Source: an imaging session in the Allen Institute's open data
# The neuron that fired after the reward it was meant to earn

A mouse was given control of a water spout through a single neuron in its motor cortex. When the neuron brightened under the microscope, the spout moved toward the mouth. In this session, logged as the animal's first, the mouse collected water on 72 of 89 trials, and the neuron's response doubled, one of the largest increases of any cell in view. That looks like successful conditioning.

The timing says otherwise. The neuron was nearly silent while it could move the spout. It burst about a second after the water arrived, when its firing could no longer earn that drop. The spout was carried mostly by small fluctuations around the cell's resting glow. Meanwhile the surrounding circuit ran through an orderly cycle of approach, licking, aftermath and pause. The chosen neuron belonged to the aftermath, and it stayed there.

## The circuit and the task

Layer 2/3 of motor cortex is a sheet of interconnected excitatory neurons. They combine input from sensory cortex, frontal cortex and thalamus, and they drive the deeper cells that project to the brainstem and spinal cord. Making reward depend on one of them, the "conditioned neuron", asks whether the brain can discover which cell matters and recruit it at the right moment.

Here 243 excitatory neurons, 150 µm below the surface of primary motor cortex, were imaged for 21 minutes in a six-month-old female mouse. They carried the calcium indicator jGCaMP8s, which brightens when a cell fires. Activity is given as a percentage rise above resting brightness, or in standard deviations (s.d.) of each cell's own signal. A "large burst" means that brightness more than doubled.

Each trial began with a sound. Brightness above a fixed threshold then advanced the spout, at a speed scaled by a gain that the experimenter could change. Thirteen steps within ten seconds made a hit, and the next lick released water. After water, the following trial waited until the neuron had quietened, and typically began seven seconds later. After a miss it began in two. The mouse sat in a tube with its head fixed, so there was no running. The first trial, which ended in a 43-second wait, is left out of the neural averages and counts.

In a preprint on this task, Daie and colleagues (2026) report that conditioned neurons typically become more active within tens of trials. Brief bursts then produce most of the spout's travel in the last second before reward. This session departs from that pattern.

## 1. The conditioned neuron bursts when drinking ends

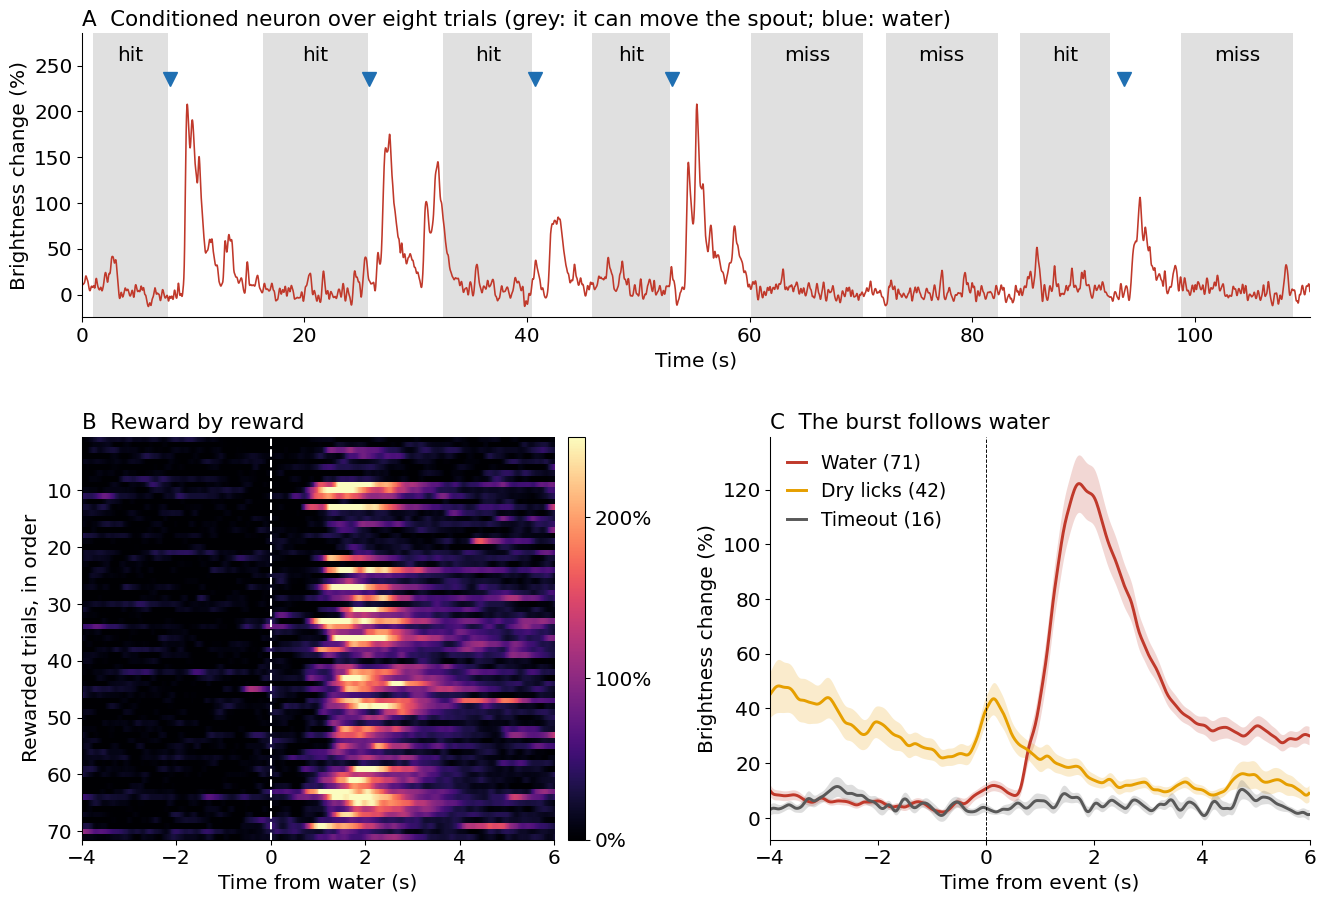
The cell produced 61 large bursts. Only one peaked while the spout was under its control, although those periods filled 49% of the time. Forty-five peaked within three seconds after water, a window covering 18% of the time. The remaining 15 came later in the gaps between trials. The cell averaged 6% above rest while it controlled the spout and 94% above rest from one to three seconds after water.

The typical burst began 1.15 s after water, peaked at 1.7 s and roughly tripled the cell's brightness. The mouse's run of licks ended at about 1.0 s, so the cell took over as the tongue stopped. Yet burst onset did not follow trial-to-trial variation in the time of the last lick (correlation 0.07).

Water mattered. From one to three seconds after the start of 42 bouts of licking at a dry spout, most of them brief, the cell averaged only 16%. Even the 11 dry bouts that lasted about as long as a drink ended without the usual burst. After timeouts the cell averaged 5%. It was not wholly selective, because dry licking drew a brief, usually small response at its onset. One large burst also followed the very last timeout, as the task was switched off.

The delay is no clock error: small brain movements lined up with individual licks, and spout steps followed the cell's signal by about 0.1 s. Nor is the burst stray light. The neuropil, the mesh of axons and dendrites around the cell, dimmed slightly while the cell flared.

The cell probably receives input tied to having consumed something. Swallowing, a paw or face movement after drinking, and a signal of success are all candidates. Layer 2/3 cells that report success after a reach are known in this area (Levy and colleagues, 2020), but this session cannot separate outcome from an unrecorded movement.

## 2. Resting glow and noise did most of the driving

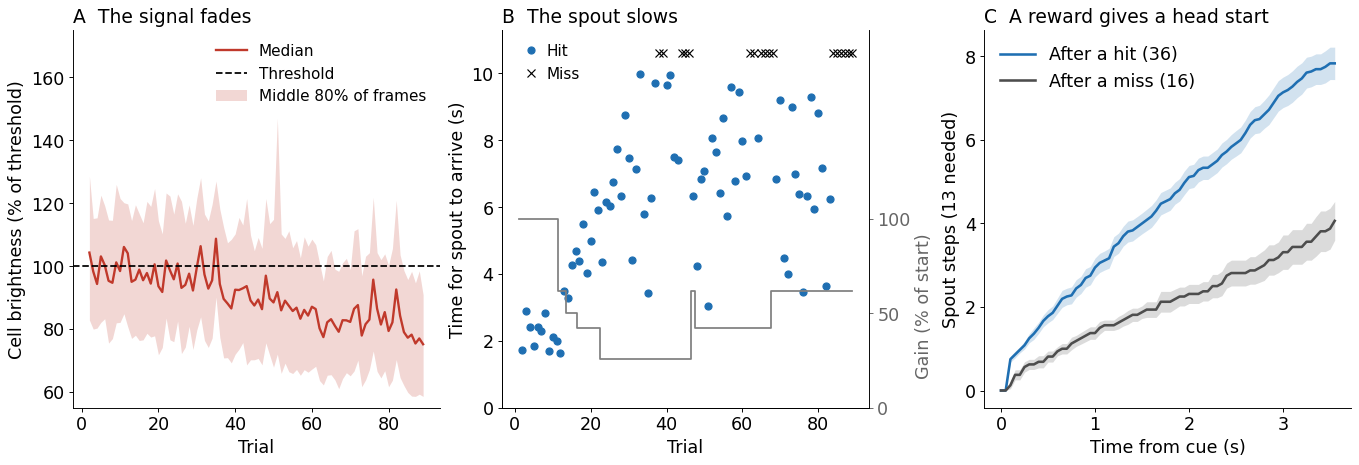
A quiet cell could win water because the threshold sat at its typical resting brightness, as is standard in this task. Single images fluctuated by about 16% of that level, so early on 48% of them crossed the threshold. Upward flickers moved the spout and downward flickers cost nothing. Of 1,096 steps, 68% came when the cell had stayed within 20% of rest for the preceding 0.6 s. Averaging the signal over a quarter of a second would have removed 63% of the drive above threshold.

The first 37 trials were all hits. Over that stretch the gain was cut to about a quarter of its starting value, and it was later partly restored. The cell's typical brightness also faded by 20% over the session, as did the whole field, through bleaching or some other optical drift. By the last ten trials only 10% of images crossed the threshold. The spout's journey lengthened from a median of 2.2 s before the gain was first cut to 6.9 s in hits from trial 23 onward, and 17 of the last 52 trials failed.

Gain and resting brightness together predicted about 70% of the variation in spout speed on held-out trials. Adding the cell's activity raised that to 88%, so its small real events did count, and increasingly so. Noise around the resting level could supply about 85% of the drive in the first 37 trials, but only about 40% afterwards. Still, the falling success rate says more about a fading signal and a lowered gain than about the mouse. It also suggests why the cell never moved its burst earlier. Water usually came without a preceding burst, so the circuit had little evidence that this neuron was the cause.

## 3. One reward helps to earn the next

The after-water activity had one route to usefulness. The cell stayed restless for several seconds after its main burst, and this spilled into the next trial. From trial 38 onward, when misses began, it stood 28% above rest just before the cue if the previous trial had been a hit, and 5% if it had been a miss. In the first three seconds of the new trial the figures were 13% and 5%. After that the difference was gone.

The spout made 7.1 steps in those three seconds after a hit and 3.3 after a miss. A lead of 2.8 steps remained after allowing for gain and fading. Outcomes came in streaks: 31 of 36 trials after a hit succeeded, against 4 of 16 after a miss.

This looks like a loop that closes through the apparatus. Water excites the neuron, its lingering activity advances the spout, and the spout brings more water. A miss breaks the loop. However, bigger bursts did not leave more activity in the next trial. They mainly lengthened the wait for it (correlation 0.65), as the rule requiring a quiet cell would predict. Slow swings in alertness could also contribute to the streaks.

## 4. Four in five neurons take a turn around the reward

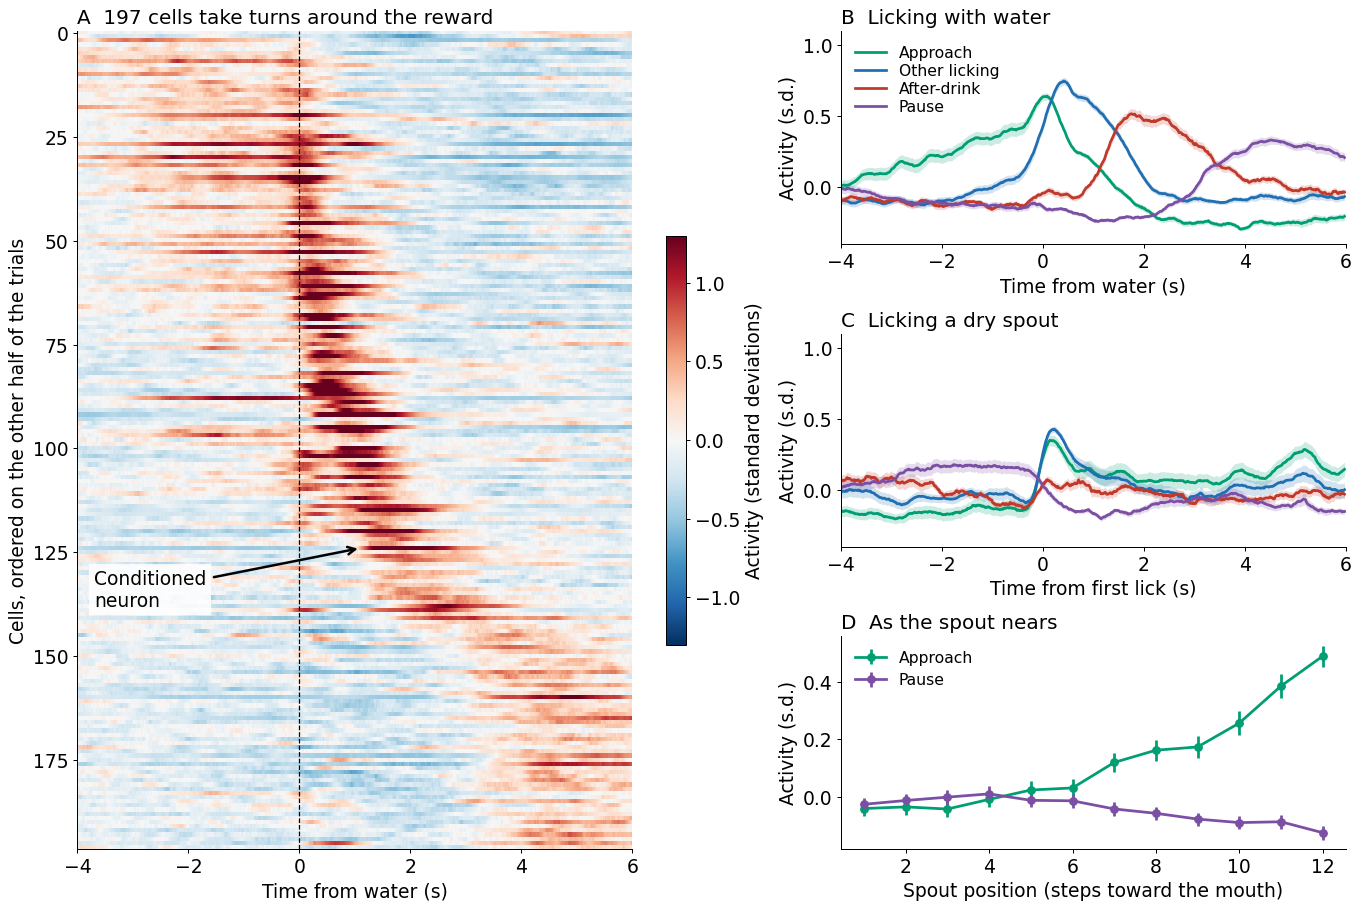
Of the 243 cells, 197 (81%) had a peak around the time of water that exceeded what arbitrary time shifts produced. Nineteen peaked before it. Ninety-nine "licking cells" peaked between 0.2 s before and 1.4 s after it. Twenty-two "after-drink cells", including the conditioned neuron, peaked between 1.4 and 3.2 s. Fifty-seven "pause cells" peaked later still, while the mouse waited for the next trial.

These names divide a continuous sequence, but its average order was dependable. A cell's peak time typically differed by only 0.2 to 0.3 s between the averages of odd and even trials, though the earliest and latest cells were less precise. In all, 174 cells kept a significant peak under stricter corrections for neuropil and brain motion. The groups were intermingled, with no detectable clustering across the imaged patch.

Dry licking replayed only the front of the sequence. It excited 60 of the 99 licking cells, which therefore have no need of water. The after-drink wave was missing. After-drink cells chosen on half of the rewards reached 0.38 s.d. at the end of the other drinks and 0.04 s.d. at the end of dry bouts. The conditioned neuron is thus the strongest member of a small class of cells that fire just after a drink.

The start of a trial, with its sound and retreating spout, excited little by comparison. Seventeen cells rose, only two of them by more than half a standard deviation. Fifty-nine fell, the conditioned neuron and many pause cells among them. At this early stage the circuit was organised around getting and taking water. The likely source of the sequence is a succession of motor commands and sensory feedback, and nothing here shows that each group triggers the next.

## 5. Approach cells and pause cells alternate

Fifty-five "approach cells" were already active from 2.5 to 0.5 s before water, and 34 of them went on to peak during licking. Their joint activity stayed flat over the first six spout steps and climbed over the rest. Because trials varied in length, distance could be separated from time. Spout position predicted 20% of this activity on held-out trials, and time since the cue predicted 4%.

They probably follow what the mouse does about the approaching spout, which in the published apparatus it can feel with its whiskers. The mouse licked ahead of 56 of 71 rewards, usually first touching the spout two steps before it arrived. Brain displacement, a rough sign of jaw and body movement, predicted 37% of the group's activity, more than position did. Away from licks, position predicted only 4%. The conditioned neuron did not join the climb. It slipped from 8% above rest to 4% as the spout neared, because activity left from the previous reward was dying away. After a miss it stayed flat.

Pause cells filled the opposite part of the cycle. They dropped by about 0.3 s.d. as the next trial began, slid a little further as the spout neared, and also fell when dry licking began. Their distinct calcium events rose from 0.9 per minute during the approach to 3.8 per minute in the pause. Some of their apparent rise may come from correcting for a dimming background. But 25 of the 57 brightened significantly with no correction at all, against 8 that dimmed.

The circuit therefore changes which cells are active when the animal settles, and does not simply fall silent. The two groups' activity was negatively correlated (−0.39), as their different phases would predict. The opposition left after removing the average task pattern was weak and vanished when somewhat less neuropil light was subtracted, so it does not show that one group suppresses the other. In whisker motor cortex, many layer 2/3 neurons are inhibited when movement starts (Sreenivasan and colleagues, 2016). Similar inhibition, recruited as the mouse moves, could hold the pause cells down. Inhibitory neurons were not recorded here.

## 6. The burst grew, along with a few distant cells

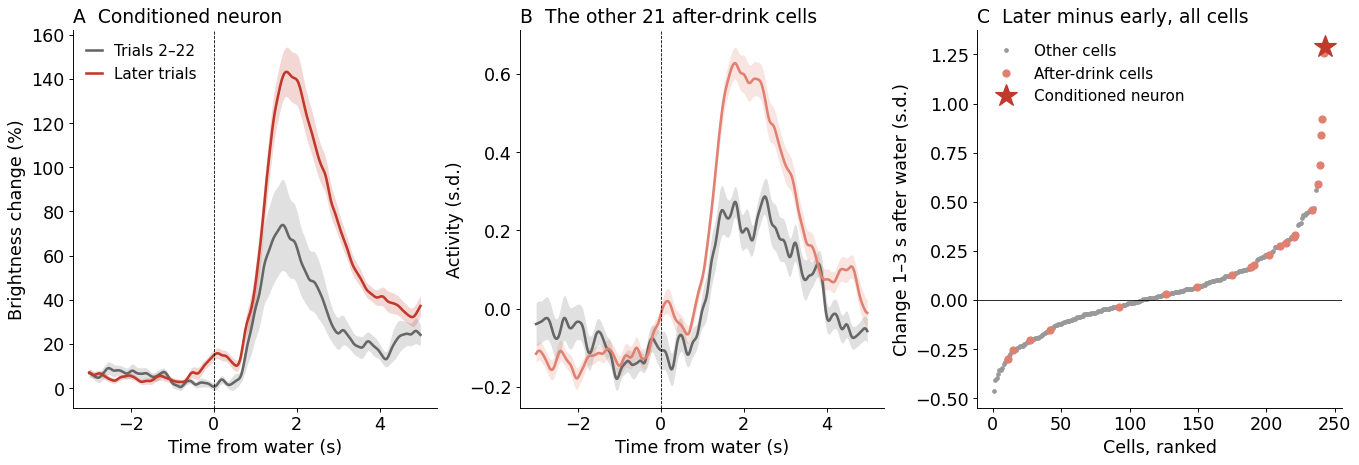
The conditioned neuron's response from one to three seconds after water doubled, from 53% in trials 2–22 to 111% from trial 23, when the gain reached its lowest. It then held steady. The change was in reliability. Large bursts followed 5 of the 21 early rewards and 40 of the next 50, and the early ones were already full-sized. Indeed, the session's very first reward, left out of these averages, drew 112%, and further bursts followed amid dry licking. The doubling was also present in raw brightness, so the fading baseline did not create it. Relative to each cell's own variability, it was narrowly the largest increase in that window among all 243 cells.

It is tempting to conclude that the brain had found the right neuron, but other cells changed too. One, about 30 cell-widths away, gained almost as much in a different way: it switched on abruptly at trial 24 and was then brighter in every phase, misses included. The five largest increases in this window all belonged to after-drink cells, and 16 of the conditioned neuron's 21 companions grew. Their average response rose from 0.20 to 0.48 s.d., while the licking cells' response during the drink stayed level (0.59 and 0.56 s.d.). The growth was uneven, since after-drink cells picked out on early trials alone barely changed (0.25 to 0.29 s.d.). It was unrelated to distance from the conditioned neuron.

In the period that counted, the conditioned neuron rose only from 4.8% to 7.5%, a marginal change. Over the first 40 trials, its growth in the last second before water ranked 144th of 243. Over the session, several other cells gained about 1 s.d. in that second. Daie and colleagues also saw conditioned neurons grow after reward, and attributed this to activity lingering from before it. Here there was almost nothing to linger.

Behaviour changed over the same stretch. Licks per drink were similar (7.5 and 8.1), but fruitless licks between trials fell from 5.5 to 1.2 per trial, as if the mouse was learning that one drop ends the trial. The licks it gave up came five seconds or more after water, however, well after the burst. A longer wait for water is also a poor explanation, since nine quick late trials drew bursts as large as the slow ones. My guess is that some unrecorded movement after drinking became more regular. Reinforcement of the conditioned neuron's group, through the head start it gives, remains possible. The growth may not last: over a week of cue–reward conditioning, Lee and colleagues (2022) found that reward responses faded in motor cortical pyramidal cells.

## 7. The burst is only loosely shared, and a brief version occurs outside the task

Cells that shared a phase of the cycle also fluctuated together, but weakly. With the average task pattern removed, pairs of approach cells correlated at 0.11 and pairs of pause cells at 0.07. Pairs of after-drink cells correlated at 0.03, no more than pairs in general. The conditioned neuron had a few closer partners, at about 0.3. One lay three cell-widths away and another about twenty, too far for shared light.

The other cells' activity in the two seconds before water did not predict the size of the coming burst. Their simultaneous activity predicted about 30% of its variation over the whole session, partly because they grew together, but only 6% within the later trials. The after-drink cells thus share their timing more closely than their size, perhaps through inputs from outside this thin plane of cortex.

Eight cells, including the conditioned neuron, were also followed for three minutes outside the task, partly before it and partly after, with no record of behaviour. Pairs that were more correlated in the task tended to be more correlated outside it (agreement about 0.5 across 28 pairs, with shared background light included). The conditioned neuron made three large bursts in that time, each lasting about half a second at half height. Its after-water bursts typically lasted 1.2 s. The cell could evidently fire hard without the task, which would make it look like a good candidate for control, but drinking gave it a longer and far more dependable drive.

## What this session adds

This is one neuron in one mouse on one day, and later sessions may have gone differently. Within those limits, upper-layer motor cortex contained a small, scattered set of cells that fired once a drink was over, and several of them strengthened within minutes. The interface happened to be attached to the strongest of them. Its place in the drinking cycle held for the whole session, even as the task came to need its activity a few seconds earlier. A high success rate and a growing response in the conditioned neuron can both appear without that neuron's bursts being used to earn the reward.

